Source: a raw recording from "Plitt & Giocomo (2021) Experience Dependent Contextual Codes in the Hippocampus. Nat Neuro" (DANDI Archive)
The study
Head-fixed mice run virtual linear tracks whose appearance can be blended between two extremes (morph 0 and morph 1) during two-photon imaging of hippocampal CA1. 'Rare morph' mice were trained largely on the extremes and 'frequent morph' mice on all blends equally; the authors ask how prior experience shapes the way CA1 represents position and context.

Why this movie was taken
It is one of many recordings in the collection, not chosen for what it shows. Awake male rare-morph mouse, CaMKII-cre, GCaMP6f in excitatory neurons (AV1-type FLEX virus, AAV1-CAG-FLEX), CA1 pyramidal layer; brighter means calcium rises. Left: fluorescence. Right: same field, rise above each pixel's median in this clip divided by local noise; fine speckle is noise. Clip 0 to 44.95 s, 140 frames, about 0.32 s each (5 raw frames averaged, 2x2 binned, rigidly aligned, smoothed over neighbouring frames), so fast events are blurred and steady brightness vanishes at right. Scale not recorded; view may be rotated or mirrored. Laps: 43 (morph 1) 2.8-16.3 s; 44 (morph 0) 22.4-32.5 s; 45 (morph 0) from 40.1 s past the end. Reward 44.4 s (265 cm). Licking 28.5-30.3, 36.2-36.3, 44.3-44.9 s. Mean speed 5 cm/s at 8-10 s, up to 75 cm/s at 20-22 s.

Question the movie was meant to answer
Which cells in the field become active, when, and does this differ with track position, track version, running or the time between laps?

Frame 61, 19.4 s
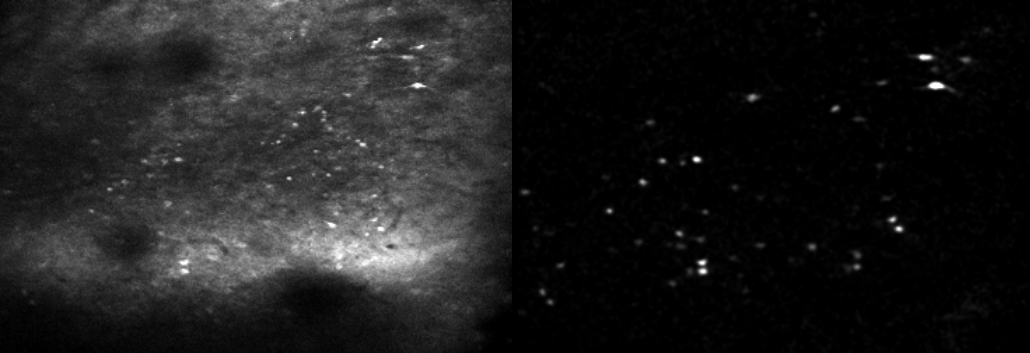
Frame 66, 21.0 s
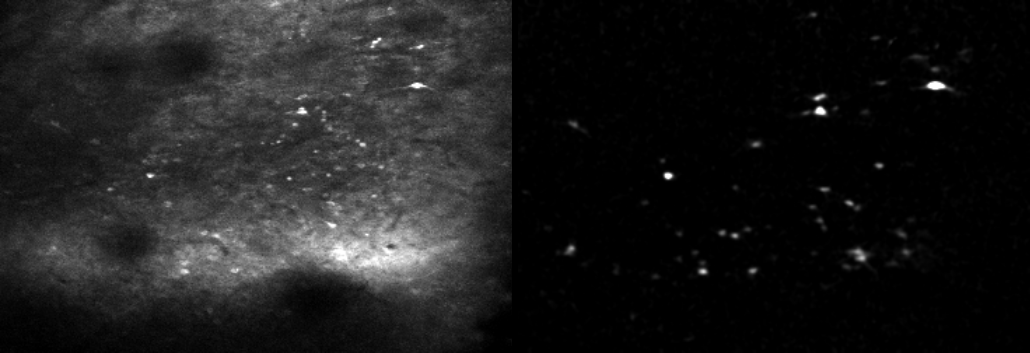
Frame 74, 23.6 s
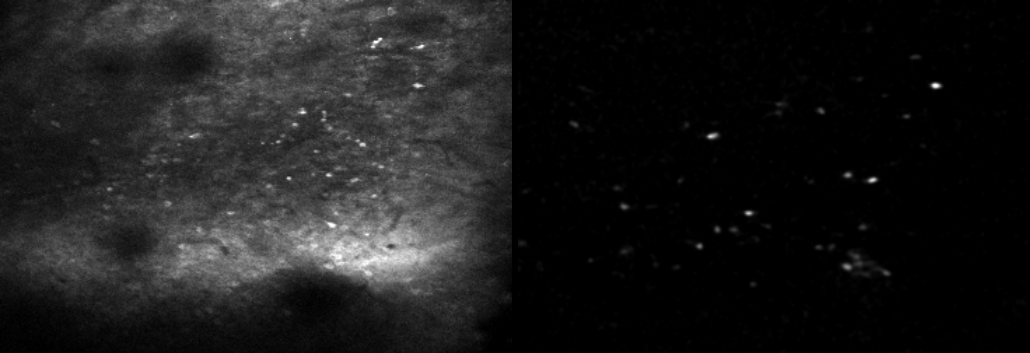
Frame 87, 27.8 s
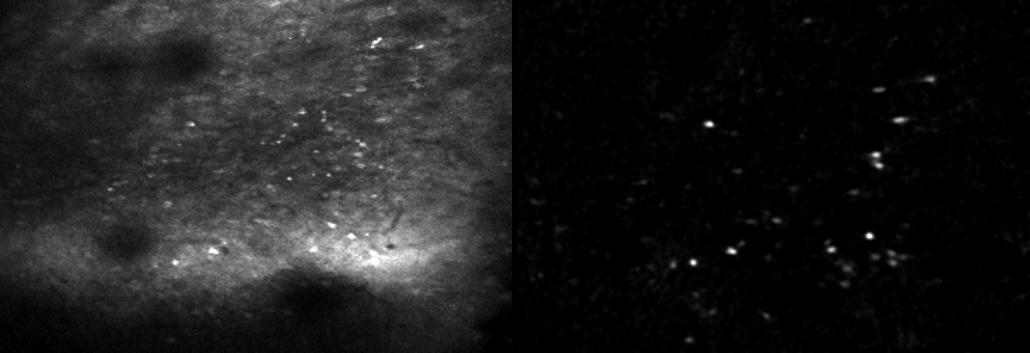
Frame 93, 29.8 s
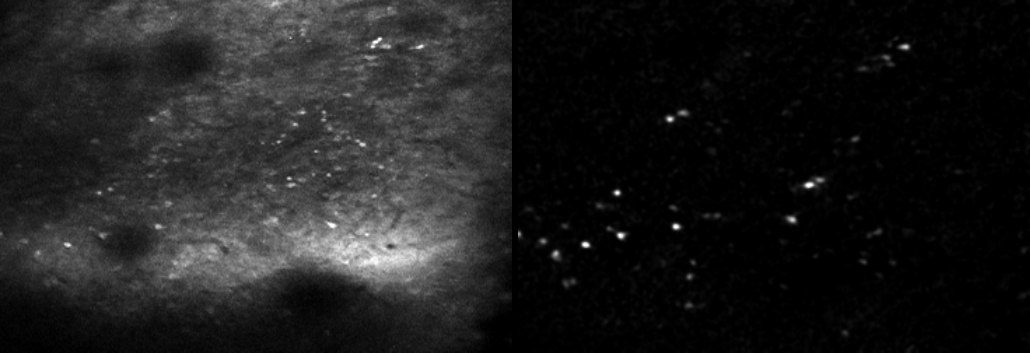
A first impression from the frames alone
The same two neighbouring neurons fire in the same order in both complete between-lap intervals. One small cell is raised at 17.8 s. Its close neighbour with a side process is strong at 20.4-21.7 s, in the interval after the morph 1 lap. In the interval after the morph 0 lap, what look like the same two bodies appear again in the same order, the first at 34.6 s and the second at 35.2-37.2 s. Their positions in the close-ups match by eye, and the side process is visible both times. The notes describe each handover separately but do not link them, and the summary reports repetition only between morph 0 laps. Inference: the interval may have its own repeating sequence, shared after both track versions. The lag differs (roughly 2.6 s in one interval, about 0.6 s in the other), so a fixed clock since lap end does not fit well, and distance run does not obviously fit either. A third neuron in the dim part of the tissue is weak at 21.7 s and strong at 33.3-37.2 s. It is also shared, but its order is not kept. The process-bearing cell also shows weaker signal at 24.3-25.5 s, so it is not strictly interval-only.

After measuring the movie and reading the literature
Two repeat neurons, no proven between-lap sequence
Two neighbouring mouse hippocampal neurons lit up in the same order in both complete gaps between laps, but across the 14 cells active in both gaps the order was no better than chance, so the matching pair is most likely a coincidence.

The decisive test, firing order over all gaps of the session, could not be run: this clip has two complete gaps. Within that limit, the observation is right and the interpretation is not supported.

Seen: two neighbouring neurons in the interior of the field, about 20 display pixels apart, brighten in 2 of 2 complete gaps in the same order. A is gap-only in this clip and starts 0.5 and 1.1 s after lap end. B starts 4.1 and 2.4 s after lap end and brightens weakly on lap 44 too. Onset lags are 3.6 and 1.3 s, longer than the blur from frame averaging. C breaks the order: last in gap 1, first in gap 2.

Tested: of 312 bodies, 14 are active in both gaps. Shifting each trace in time predicts 13.1 (p 0.43). Order agrees in 59% of pairs against 55% (p 0.38), and a neighbour pair with matching order turns up in 62% of shifted data sets. My earlier overlap estimate assumed independent cells and was biased; this replaces it. The same test finds repeats between the two laps of the same track in this clip: 12 cells at matched latency against 2.9.

Against this reading: at the loosest threshold, membership (24 against 17.1, p 0.04) and latency match (7 against 3.2, p 0.04) exceed chance. At the middle threshold the latency match is 5 against 2.3 (p 0.05); at the strictest it is gone. The values are uncorrected. A few cells that respond after lap end, A perhaps among them, therefore remain possible.

The second R5 movie shows the same field, offset by 57-58 and 16-17 pixels in 7 of 7 patches. A and B are both silent in its 2 complete gaps. B, but not A, is active in the partial gap at the start. This is weak negative evidence, because same-track laps also repeat poorly there, and the time between the two recordings is unknown.

Elsewhere, gap cells do recur: in R3, 12 shared against 3.6, 10 against 2.0 and 9 against 3.6 for three gap pairs (p at most 0.015); in R1, 6 against 0.4. The gaps compared include ones following different tracks. Their membership and, in R3, timing repeat; a fixed order is not established (R3 complete gaps, p 0.08). Whether cause is the visual change at lap end, time, or path integration is untested. This holds for these two mice only. It resembles teleport-period activity in PMC11964937 and early-delay time cells in PMC12343883.

Conclusion, inferred: the A-B match is probably a coincidence (about 70%), with a post-lap response in A the main alternative (about 20%). The source paper could not be opened. Nothing is established as new.

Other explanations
1. Cell A (and a few others) responds just after lap end, without an A-then-B sequence: about 20%. For: A 0.5 and 1.1 s after lap end, 2 of 2; borderline excess of latency-matched cells; recurring gap cells in R3 and R1. Against: gap-only and latency-matched cells are 3 against 1.6 expected (p 0.21); A silent in 2 of 2 complete gaps of movie 548.
2. A between-lap sequence containing A and B, shared after both tracks: about 8%. For: the pair; order p 0.02 in one test of several. Against: order at chance in the time-shift null at all 3 thresholds; C reverses; no repeat in 548.
3. Artefact or wrong identity: under 2%. Centroids match within 0.3 px; signals are in the fluorescence panel.
4. Running speed drives B: not formally tested. B starts at about 75 cm/s in gap 1 and 34 cm/s in gap 2 (record).
Could processing make it? Averaging 5 frames and smoothing blur onsets by roughly 0.3-0.6 s, less than the 1.3 and 3.6 s lags, so the order is not made by processing. The left panel is also averaged, aligned and smoothed, but it does not use the median subtraction of the right panel. Excerpting matters most: only 2 complete gaps make a chance match easy.

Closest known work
PMC11964937 (opened, passages read), nearest: mouse CA1 two-photon imaging on two virtual tracks; population activity during the 2-s dark teleport closes a ring linking trial end to the next start. Same: organised activity between laps. Differs: population level, fixed gap, no neighbouring pair.
PMC12343883 (opened, passages read): rat CA1 time cells confined mainly to the first seconds of 10-s and 30-s delays, similar in both. Same idea as recurring early-gap cells. Differs: rats, electrophysiology, memory delay.
PMC12712063 and PMC12588557 (opened, keyword passages only): time or distance ramping, and odour-delay sequences in CA1; related only.
Left as new: nothing established.

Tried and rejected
Single clocks for B (time since lap end, distance, time to next lap): inconsistent over 2 gaps.
First 2 s after lap end only: main 2 shared against 0.9 (p 0.23); 548 3 against 2.0 (p 0.31); hypergeometric, so subject to the bias noted above.
Movie 548 as a negative test is weak: gaps share 7 against 6.8 (p 0.52), but its same-track laps also barely repeat (laps 87-88: 53 against 46.6, p 0.14, order 0.57; laps 88-89: 39 against 39.6, order 0.51, though latency matches 12 against 6.6, p 0.013). B and C are active there in the partial gap before lap 87 (B peak 18 at 2.6 s, C peak 12.5 at 0.6 s) and B again on lap 87. This speaks for some gap activity of B and C; A is silent then.
Main partial gap (0-2.8 s): A, B and C all silent.
Body 8 px from A in 548: fires 22.3-23.3 s, on a lap.
R3 order is not secure: complete gaps 0.90 but p 0.08 in the time-shift null; rank correlation significant in 1 of 3 gap pairs (quiet before lap end required in the later gaps only).
R1 gaps: 6 shared against 0.4, order 0.60 on few cells and coarse timing; F5: 1-6 events per gap.

